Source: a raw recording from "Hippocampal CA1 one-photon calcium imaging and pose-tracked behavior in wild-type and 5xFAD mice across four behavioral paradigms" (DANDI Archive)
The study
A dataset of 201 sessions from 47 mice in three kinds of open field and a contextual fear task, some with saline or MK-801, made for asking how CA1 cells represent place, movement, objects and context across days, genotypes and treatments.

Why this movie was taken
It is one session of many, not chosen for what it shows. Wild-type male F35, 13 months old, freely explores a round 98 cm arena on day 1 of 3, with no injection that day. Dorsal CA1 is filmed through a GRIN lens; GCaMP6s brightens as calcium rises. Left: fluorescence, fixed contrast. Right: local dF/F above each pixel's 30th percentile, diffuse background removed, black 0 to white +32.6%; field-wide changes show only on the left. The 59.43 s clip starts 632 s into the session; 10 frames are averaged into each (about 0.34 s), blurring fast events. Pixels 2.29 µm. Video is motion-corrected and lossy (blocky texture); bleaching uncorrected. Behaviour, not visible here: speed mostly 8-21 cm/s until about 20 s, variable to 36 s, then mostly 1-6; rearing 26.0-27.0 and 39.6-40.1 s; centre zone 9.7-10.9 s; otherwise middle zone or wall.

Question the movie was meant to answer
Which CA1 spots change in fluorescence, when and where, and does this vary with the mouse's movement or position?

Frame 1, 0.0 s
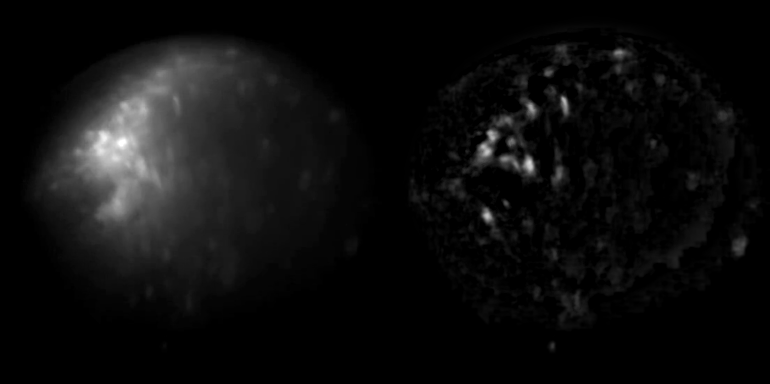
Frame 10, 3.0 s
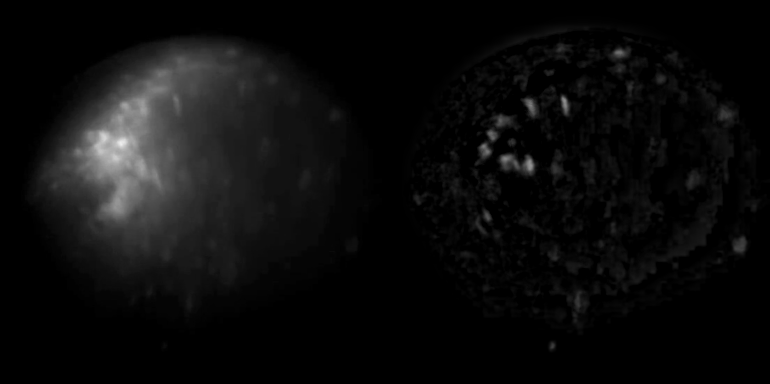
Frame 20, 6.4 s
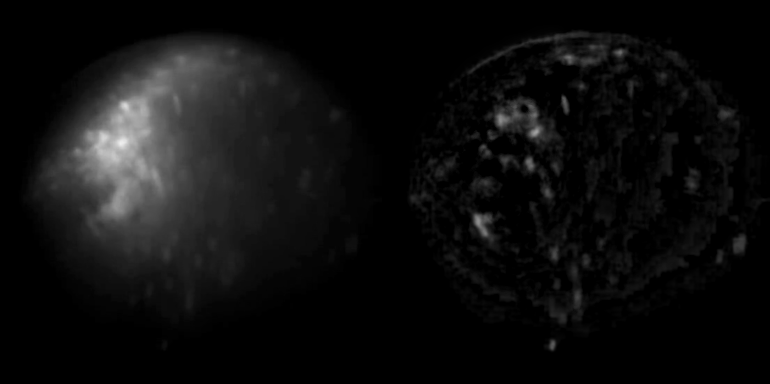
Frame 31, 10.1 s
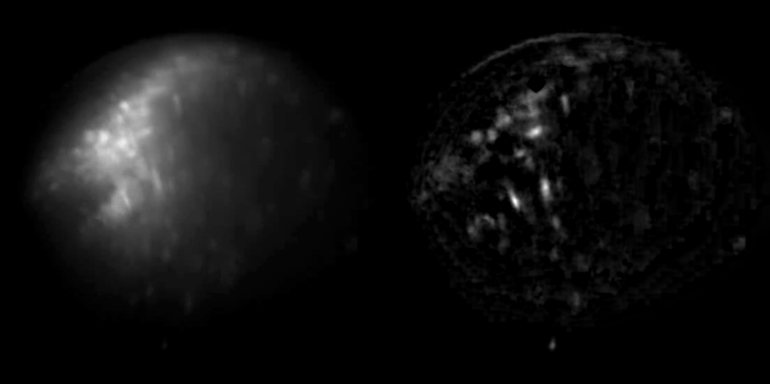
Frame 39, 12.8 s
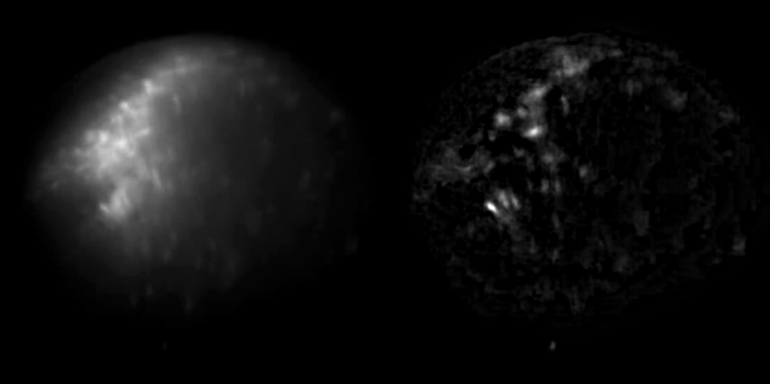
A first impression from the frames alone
Diffuse fluorescence follows running, while the number of active sources does not. Measured in the notes: r = 0.82 with speed (0.56 detrended), against r = 0.09 for source onsets, and positive in five other sessions with variable strength. The dimmer tissue falls to about half between 22.8 and 24.8 s, a very large change for averaged neuropil. Inference: locomotion-linked input or neuromodulation in neuropil or glia is possible, but so are blood volume, axial motion and a change in light. The size and abruptness of the fall make the optical explanations worth testing first.

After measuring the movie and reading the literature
Hippocampal background glow rises and falls with running
In five of six one-minute movies the diffuse glow of the mouse hippocampus was brighter when the animal moved faster, but the apparent halving when this mouse stopped is mostly an effect of a clipped black level, and one colour cannot show whether calcium, blood or optics causes it.

The tests that would settle the cause cannot be run: there is no calcium-insensitive channel or lamp record, and pixels outside tissue are clipped to zero. What is seen is a link; why it happens is untested.

In five of six one-minute clips, from four of five mice, the diffuse CA1 glow is brighter when the mouse moves faster. In this clip r is 0.80, or 0.52 after removing the slow trend, and it holds in both halves. Pairing each movie with its own speed beats swapped pairings (p=0.0014). The sixth, F28, has the highest mean speed and no link (r=0.04), so it is not universal.

The drop at 22.8-24.8 s is real but its size misleads. The dimmest tissue falls by half, the brightest by 8%. In absolute units the fall is about 8 in dim tissue and 14-16 in bright. With 41% of the picture exactly black, percentages in dim tissue are inflated. A plausible but unmeasured black pedestal gives 6-17% across the field.

Does the number of active sources ignore running? Here the relation is weak (r=0.22), but in four of five other movies it is 0.46-0.65. Yet counted onsets do not explain the speed link: it survives their removal in five of six movies (partial r 0.45-0.71).

I lean, at about 50%, to summed calcium signal from neuropil and out-of-focus cells. Even tissue far from any detected source follows onsets smoothed by two seconds in six of six movies, but here only at r=0.20. Against this, summed source activity is unrelated to the glow in this clip, and in F40 the onset relation vanishes once speed is removed (0.03).

Blood or tissue optics remain serious. CA1 blood volume follows running in rats, and calcium-insensitive GFP rises about 1% at running onset in mouse cortex; that is smaller, but its sign matches. A lamp or gain change is not excluded: static contrast drops about 13% in the dip and returns. It fits less well because no single gain and pedestal describes the field, the fitted pedestal differs between sessions, and later the glow recovers without the contrast. Defocus is unlikely, although residual shifts below 0.2 px do correlate with the glow.

The nearest paper I opened (CNMF-E) already describes large, fast background fluctuations in microendoscope movies and names these same causes. What is left is a small count tying them to speed in CA1. The record does not mention it and its paper was not found. This is an ordinary confound; a second colour would settle its source.

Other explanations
1) Blood or tissue optics changing with locomotion, about 28%. FOR: hippocampal blood volume follows speed, CA1 peaking about 1.6 s later (PMC7713412, rats); calcium-insensitive GFP rose about 1% at running onset in mouse cortex (PMC12119086), so the sign does not exclude it; glow-speed survives onset removal in 5 of 6; F40 fits best one bin late (0.82 vs 0.72). AGAINST: GFP effect is far smaller than the 6-17% here; more absorption should normally dim; main movie fits lag 0 (0.52) better than +2 s (0.27), at 2 s resolution only.
2) LED output, gain or black level, about 15%. FOR: near-synchronous field (block lags -0.13 to +0.05 s); pooled static contrast falls 12-14% in the dip and recovers (fine band 1.10, 0.96, 1.09); a faint spot outside the main disc follows the glow (r 0.85), but may be a cell. AGAINST: gain plus pedestal fits worse than a free map; fitted pedestal differs between two sessions of one mouse (60 vs 30); at 49-50 s the glow is back near 20 while contrast stays 0.81-0.88; spots do not share one factor (25 of 38 weaker in the dip, but 16 of 38 weaker still at recovery); half-fall times spread 23.0-23.5 s; a 2 s slope, not a step.
3) Axial motion or defocus, about 5%. AGAINST: fine/mid contrast ratio steady in the dip (1.00, 0.99, 1.01); lateral residual shift at most 0.2 px, though it correlates with the glow (r -0.51), so tiny movement does accompany it.
4) Bleaching: may contribute to the slow decline, not to reversible dips.

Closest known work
Nearest opened: PMC5871355 (CNMF-E, in part). Microendoscope background varies more than single cells on the same timescale, attributed to out-of-focus neurons/neuropil, blood and z drift. Same phenomenon; striatal example and no running link in the passages read. What is left as new: only the count that, in CA1 here, it follows speed in 5 of 6 clips.
PMC6338468 (in part): field-wide neuropil signal through a GRIN lens in freely moving mice, read as collective activity; striatal cholinergic neurons.
PMC7713412 (in part): rat CA1 blood volume follows speed; ultrasound, not fluorescence.
PMC12119086 (in part): GFP changes with locomotion in mouse cortex; a direct warning.
PMC12219470 (in part): dual-channel CA1 miniscope with static dTomato, the needed control; no field-wide speed modulation in passages read.
PMC9908073 (in part): contour-free decoding, background removed first.
PMC12405281 (in part): 5xFAD CA1 miniscope during fear conditioning; nothing on diffuse signal in passages read.
Abstracts only: PMC9452968, PMC12509495 (septo-hippocampal cholinergic activity and speed), PMC8160329 (weak hippocampal neurovascular coupling).

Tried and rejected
Uniform additive glow (R2 0.839 in dim tissue, 0.479 over all unclipped tissue) and gain plus pedestal (0.846, 0.55): neither complete. Defocus: not in the dip. Travelling wave: right side later by up to 0.5 s in one fall, but whole-clip block lags about 0.1 s, so not claimed. Per-spot common factor: too variable to decide.
Could processing make it? Averaging 10 frames (0.34 s) and resizing cannot create a 2 s change or a speed link. Fixed contrast excludes display rescaling. Clipping at zero does inflate percentages in dim tissue. Lossy compression could distort static-spot contrast and faint edges. Field-wide change is removed from the right panel, so all measures use the left. Clips are one minute from 12 min sessions, with speed in 2 s bins, so fine lags are untestable.

